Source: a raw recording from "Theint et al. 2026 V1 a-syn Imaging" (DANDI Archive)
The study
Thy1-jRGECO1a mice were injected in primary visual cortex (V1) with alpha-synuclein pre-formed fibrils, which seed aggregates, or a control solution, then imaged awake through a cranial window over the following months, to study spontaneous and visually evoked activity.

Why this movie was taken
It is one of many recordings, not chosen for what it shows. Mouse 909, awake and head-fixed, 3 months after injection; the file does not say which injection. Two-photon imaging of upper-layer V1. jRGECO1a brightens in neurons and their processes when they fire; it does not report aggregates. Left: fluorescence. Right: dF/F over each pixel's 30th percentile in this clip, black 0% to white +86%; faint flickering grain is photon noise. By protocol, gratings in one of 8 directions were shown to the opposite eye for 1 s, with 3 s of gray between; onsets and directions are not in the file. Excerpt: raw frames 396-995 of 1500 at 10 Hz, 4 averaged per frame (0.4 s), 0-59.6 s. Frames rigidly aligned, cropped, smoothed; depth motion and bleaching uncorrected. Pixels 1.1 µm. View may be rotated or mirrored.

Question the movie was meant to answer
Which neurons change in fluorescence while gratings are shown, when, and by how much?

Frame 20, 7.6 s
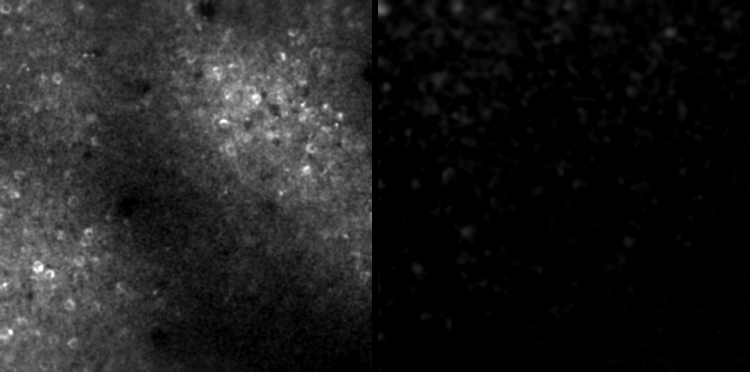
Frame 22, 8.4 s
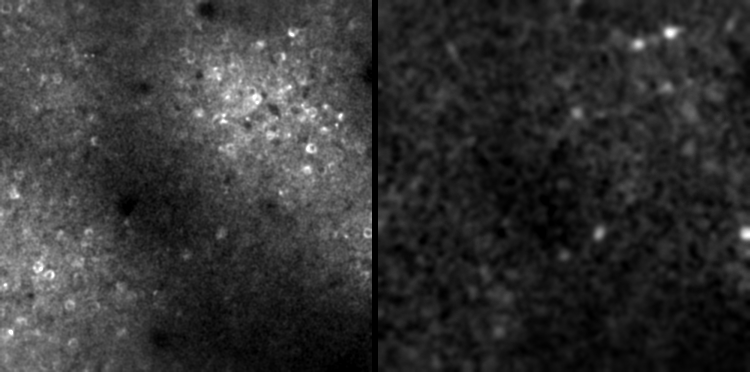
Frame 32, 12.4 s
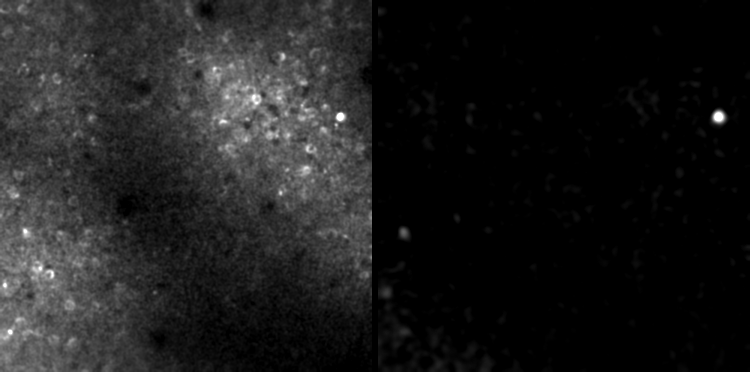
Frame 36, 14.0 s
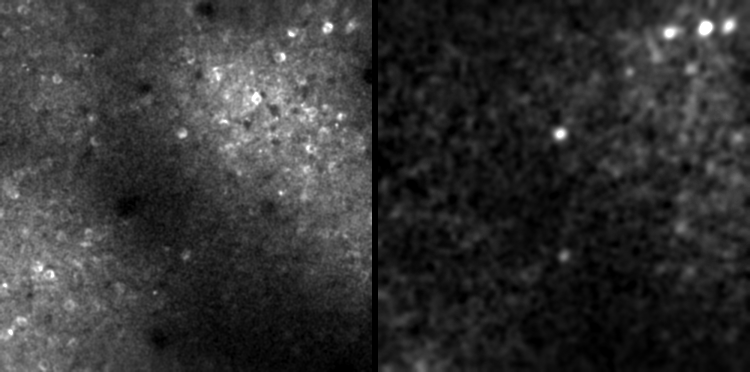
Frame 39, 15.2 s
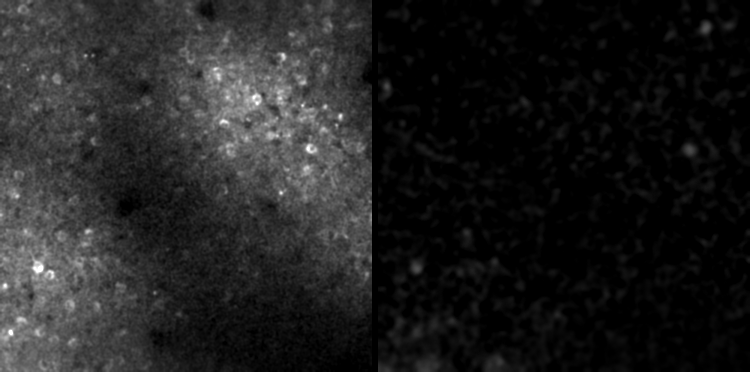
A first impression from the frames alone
Two distant neurons fire on several of the same trials, about 0-0.4 s apart. Seen in the frames and notes: the dark-gap soma is raised at 6.8 (faint), 14.8, 18.8, 26.8, 46.8, 50.8 and 58.8 s. All of these times share one 4 s phase; it also fires off phase at 52.4 and 59.6 s. The opposite-patch soma is raised at 6.8, 15.2, 22.8, 27.2 and 59.2 s, at the same or a slightly later phase. They coincide within 0.4 s in four cycles (near 6.8, 15, 27 and 59 s), while each also fires without a clear response from the other, for example near 22.8 s and 18.8 s. A shared trial phase alone explains the timing but not the choice of trials. Inference: they may prefer the same grating direction, or belong to one ensemble activated at the end of the surge. The events were selected by eye and several are weak.

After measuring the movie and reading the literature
Two distant V1 neurons share some response trials
Two visual-cortex neurons about 0.22 mm apart lit up together in five of fifteen presumed picture presentations, but each also fired without the other, and one minute of film cannot tell a shared preference or partnership from chance among the many pairs that could have been picked.

What cannot be tested comes first: the file has no grating directions, behaviour or treatment, so neither co-tuning nor ensemble membership can be checked.

Seen: the soma beside the dark gap and the bright soma in the opposite patch both brighten in 5 of 15 four-second cycles, one alone in 4, neither in 6. The joint cycles are near 6.8, 15, 27, 47 and 59 s; the reader missed the one at 47 s, and an off-phase gap event at 21.6 s. Cell-free spots exceed the same threshold in under 1% of these frames. The cells are 219 µm apart and residual motion is at most 0.4 px. There is no firm order of firing: the patch cell is often already up when the gap cell peaks.

Timing is grating-like by inference from the protocol: 65% of active cells in this field lock to 4 s, against 14% in the same mouse's spontaneous clip, although the gap cell alone fits 6.4 s better.

Is the choice of trials shared beyond phase? Tests disagree. For: response-window peaks covary over 15 cycles (r=0.58, p=0.011; rank 0.65, p=0.002-0.007), also after removing population mean or global brightness. Against: coincidence counts give p=0.011 at one threshold but 0.075-0.23 at five others. Whole-trace correlation has p about 0.16, and drops to 0.08 without the 26.8 s cycle; window peaks without it give p=0.08. An 8 s shift correlates as well as no shift. Unclipped pixels weaken the link (p=0.03-0.05). Counting the choice of partner gives p=0.09. Thirty of 3,403 pairs rank higher, against 16 expected, so some covariation exists in the field, but this pair is not special; across six clips 2.6-8.2% of far pairs pass a 5% test, 7.0% in the spontaneous clip.

Could processing produce it? Rigid alignment and projection cannot make isolated somata brighten. Four-frame averaging blurs order within 0.4 s, so sub-frame lag is unknowable. Display clipping truncates the patch cell. The excerpt is 40% of the recording, and 15 trials would catch a true correlation of 0.3 only 25% of the time. A one-minute excerpt plus selection by eye could produce the apparent partnership.

The nearest opened paper shows that similarly tuned V1 cells covary over long distances. Nothing new remains. The source preprint could not be opened; its record does not mention this. Verdict: real events, inconclusive partnership, ordinary biology. The labelled full recording would decide it.

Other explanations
1. Overlapping orientation/direction preference: about 28%. For: window covariation and phase lock; the field-wide excess of correlated pairs. Against: not testable directly; 5 joint cycles of 15 exceed the roughly two expected for one of 8 directions if balanced (inference), though two opposite directions or broad tuning would fit; no similarity at any cycle lag to reveal a repeated order.
2. Common ensemble or state: about 14%. For: a third ROI (50,211) rises with both at 27, 47 and 59 s, and (78,262) at 27 and 59 s; the spontaneous clip has a similar pair excess. Against: survives removing population mean and global brightness, which argues against a field-wide state but not a small ensemble; depends heavily on the 26.8 s cycle.
3. Motion, neuropil or optical cross-talk: about 3%. Against: at most 0.4 px shift; traces nearly uncorrelated with global brightness (0.13, -0.13), cell-free spot pairs show chance correlation (4.9% above 0.44). For: first joint frames are bright field-wide (69th-94th percentile).

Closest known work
Nearest: PMC13012721 (opened in passages): awake mouse V1 and higher areas; signal correlation is the strongest factor regulating noise correlations, over millimetres. Same: separated, similarly tuned cells covary over trials. Differs: thousands of cells, known stimuli. Nothing is left as new here.
PMC4040453 (opened in passages): mouse V1; noise correlation falls with distance and rises with signal correlation; preferred direction does not depend on distance. Same: pairwise trial covariation. Differs: directions known, many trials.
PMC8643497 (opened in passages): striatal fibrils; pairwise S1 correlations rise during whisking, unchanged when stationary. Same: fibril model, pair correlations. Differs: region, injection site, no gratings.
PMC8376248 (not opened; abstract opening): V1 ensembles in spontaneous and evoked activity, tracked over weeks.

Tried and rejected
- Sliding-offset 14-cycle amplitudes: rho 0.71 (p 0.0007), 0.40 (p 0.08), 0.20 (p 0.24) by offset; all omit the joint 59 s cycle. Replaced by 15 complete windows; the choice of window matters.
- Amplitude measure: rho p 0.007 (max), 0.022 (mean), 0.017 (top-2); without 26.8 s, r 0.41, 0.41, 0.34, p 0.08-0.12.
- Lag specificity: at zero lag the raw correlation ranks 3rd of 150 circular shifts; an 8 s shift is as high (0.41), 20 s is 0.35.
- Fixed stimulus order at lag 8: none (-0.13 to -0.22).
- Neuropil or global brightness as cause: rejected.
- Fixed delay: not supported.
- Simulated power of the 15-trial test: 25% at true r 0.3, 73% at 0.6, 97% at 0.8.

